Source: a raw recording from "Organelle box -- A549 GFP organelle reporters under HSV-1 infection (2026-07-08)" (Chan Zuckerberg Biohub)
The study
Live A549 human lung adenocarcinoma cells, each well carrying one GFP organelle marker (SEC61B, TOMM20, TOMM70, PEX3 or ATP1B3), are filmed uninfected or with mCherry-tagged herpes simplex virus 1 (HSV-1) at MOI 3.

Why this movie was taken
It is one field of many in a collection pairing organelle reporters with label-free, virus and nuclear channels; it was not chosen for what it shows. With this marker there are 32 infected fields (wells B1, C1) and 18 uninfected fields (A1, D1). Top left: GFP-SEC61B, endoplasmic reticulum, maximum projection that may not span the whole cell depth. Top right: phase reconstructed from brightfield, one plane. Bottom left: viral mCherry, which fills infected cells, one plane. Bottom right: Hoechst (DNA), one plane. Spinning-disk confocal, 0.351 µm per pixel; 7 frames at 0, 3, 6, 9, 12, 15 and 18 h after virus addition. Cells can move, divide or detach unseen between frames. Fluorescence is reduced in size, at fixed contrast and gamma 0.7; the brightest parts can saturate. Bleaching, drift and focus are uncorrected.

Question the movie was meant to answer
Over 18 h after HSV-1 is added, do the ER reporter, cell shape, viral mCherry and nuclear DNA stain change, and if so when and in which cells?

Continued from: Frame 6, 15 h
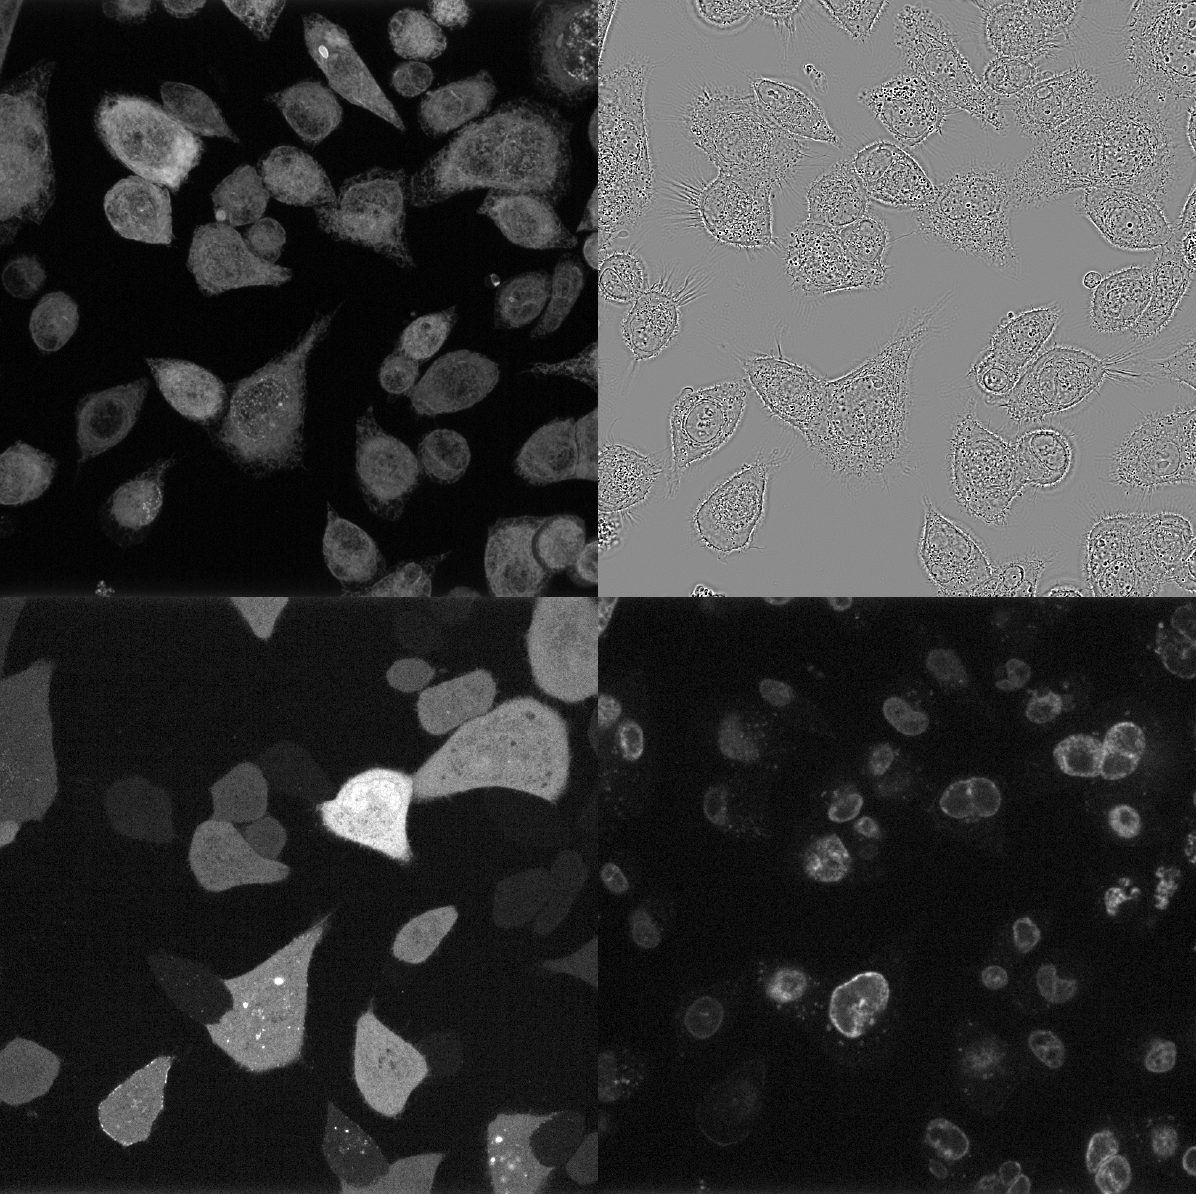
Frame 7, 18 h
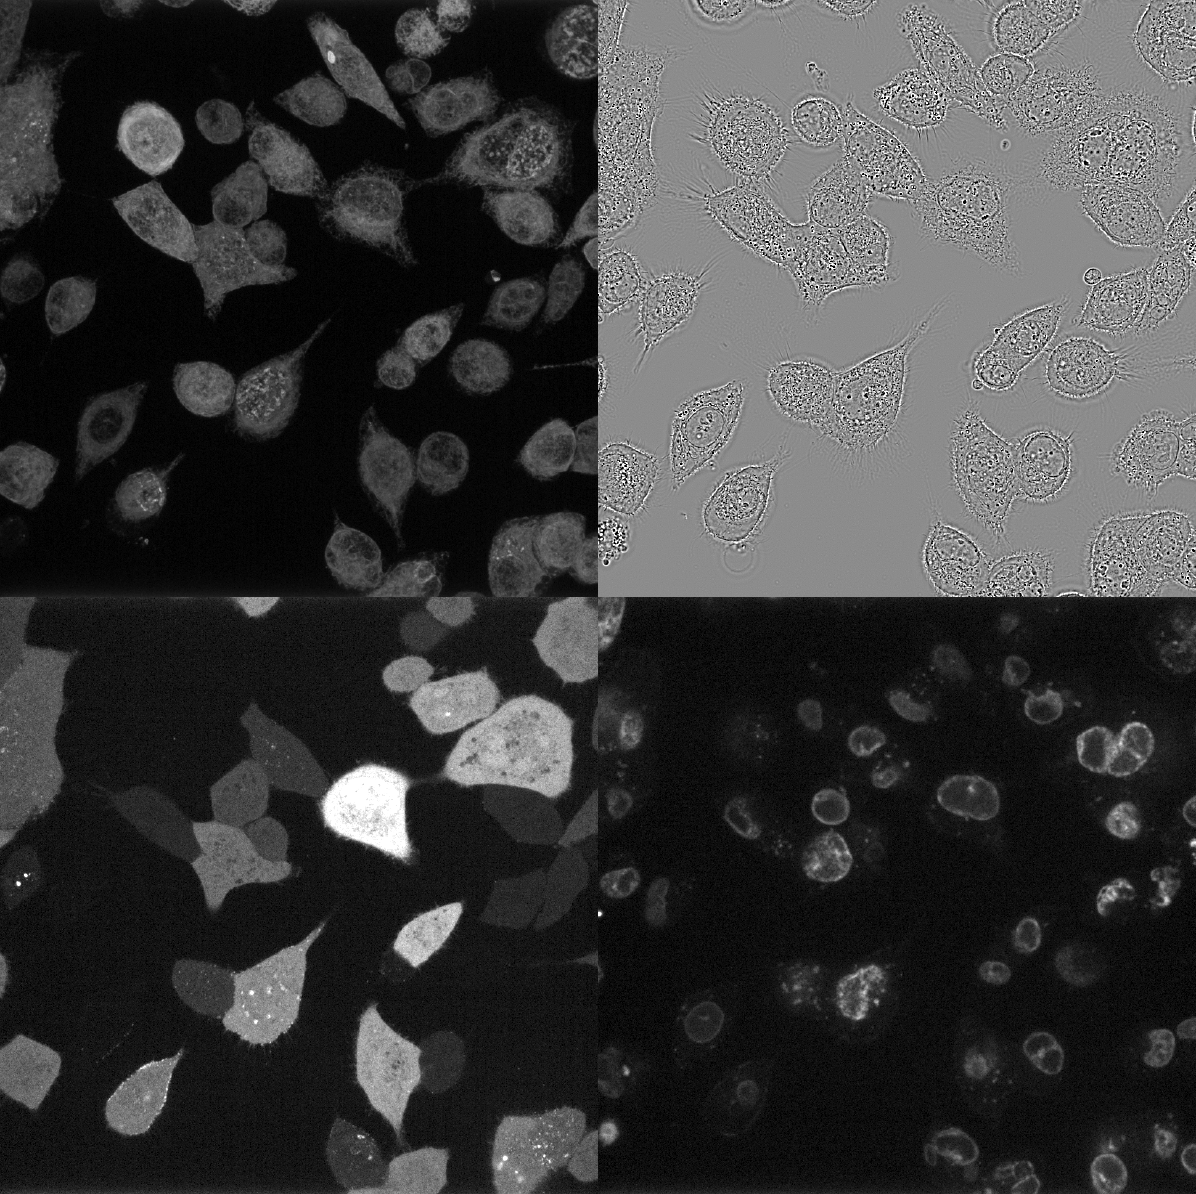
The most advanced infections are now remodelling membranes around the nucleus. In the large spread cell, the fine SEC61B spots of 15 h become bright spots and short strands, densest over one of its paired nuclei, whose DNA rims have sharpened; the tailed cell has more such spots, and its DNA rim has become irregular and clumped. Uninfected cells of this marker show no comparable spots over their nuclei at this age, and other infected fields do. This recurrence suggests nuclear-envelope folding or ER reorganisation, perhaps linked to viral egress. The spots do not coincide with mCherry puncta in the large or tailed cell, which weakens the autofluorescence explanation. The brightest cell shows no such spots, so reporter level alone does not predict them.

mCherry roughly doubles in the small spindle and in the small cell beside the large one. The brightest cell also rises but now saturates, so its gain is a lower limit. In the large and tailed cells concentration rises partly because they contract; the tailed cell gains little. New weak positives keep appearing, and about three quarters of the cell area is now positive.

Contraction also occurs away from visible infection: three reporter-negative cells round up, so rounding remains a poor sign of infection in any one cell. The two cells with clumped DNA stay attached; their chromatin is still bright and irregular, now pierced by dark holes, so one plane cannot separate fragmentation from margination.

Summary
HSV-1 turns A549 nuclei into sites of viral replication and draws on the host's protein-making and membrane systems. Infection advanced at a different pace in each cell. At 0–3 h the cells were mostly spread, with lacy SEC61B-marked ER, textured interphase nuclei and no mCherry. By 6 h many had rounded, nearly all before any clear reporter, and cell cover fell from about 69% to 55%, then to 37% by 18 h. mCherry was just emerging in one contracted cell at 6 h, was clear in a few at 9 h, spread at 12 h and rose steeply to 18 h, leaving some cells dim or negative. Several positive cells re-spread meanwhile. DNA moved into nuclear rims from 9 h, more widely by 15–18 h, as expected if viral replication compartments push chromatin outward [PMC6832731]. SEC61B spots over a few such nuclei appeared at 15 h and strengthened by 18 h.

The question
All four change. Viral mCherry covers about 12% of cell area at 9 h, 39% at 12 h, 65% at 15 h and 75% at 18 h, very unequally between cells. Nuclear DNA goes from textured interphase chromatin to rims around dark interiors, first clear in single cells at 9 h and common at 15–18 h. Shape changes by 6 h, but rounding also affects reporter-negative cells and sometimes reverses. ER mostly follows shape until 15–18 h, when several positive cells form perinuclear SEC61B spots.

Three uninfected fields from two wells keep spreading over 18 h (cover 40–69% rising to 84–94%), with no rounding wave, mCherry or perinuclear spots. Two other infected fields, one from the second infected well, repeat the rounding, reporter rise, strong rims and spots. The field-wide changes therefore follow exposure to virus, though cause in a single reporter-negative cell is unproven. Hoechst fades in uninfected fields too, so its dimming is not specific. Mean SEC61B over cells falls about 30% in infected fields against 7–16% in two uninfected ones; host shutoff is possible, but shape and focus could contribute.

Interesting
1. A DNA rim without mCherry. One spindle-shaped cell beside the open ground has a textured nucleus at 9 h and a thin DNA rim that builds from 12 to 18 h, with mCherry at background throughout. Rims this weak also occur in a minority of uninfected nuclei, so it need not be infected; strong rims are the better viral sign. Stain for ICP4 and ICP8.

2. SEC61B spots do not track reporter level. They form in the tailed and large cells but not in the brightest. They could be nuclear-envelope folds or reorganised ER linked to egress. I am moderately confident they are membrane structures, since they do not coincide with mCherry puncta, less so of the link. Use z-stacks, lamin and UL34 staining, electron microscopy and a UL34-null virus.

3. Some infected cells re-adhere. Rounded cells flatten between 9 and 15 h while mCherry rises, although total cover does not recover. Uninfected fields never round en masse, so this looks like a partly reversible response to the inoculum; whether it needs viral gene expression is unknown. Compare mock-treated, UV-inactivated-virus and infected wells, with focal-adhesion imaging.

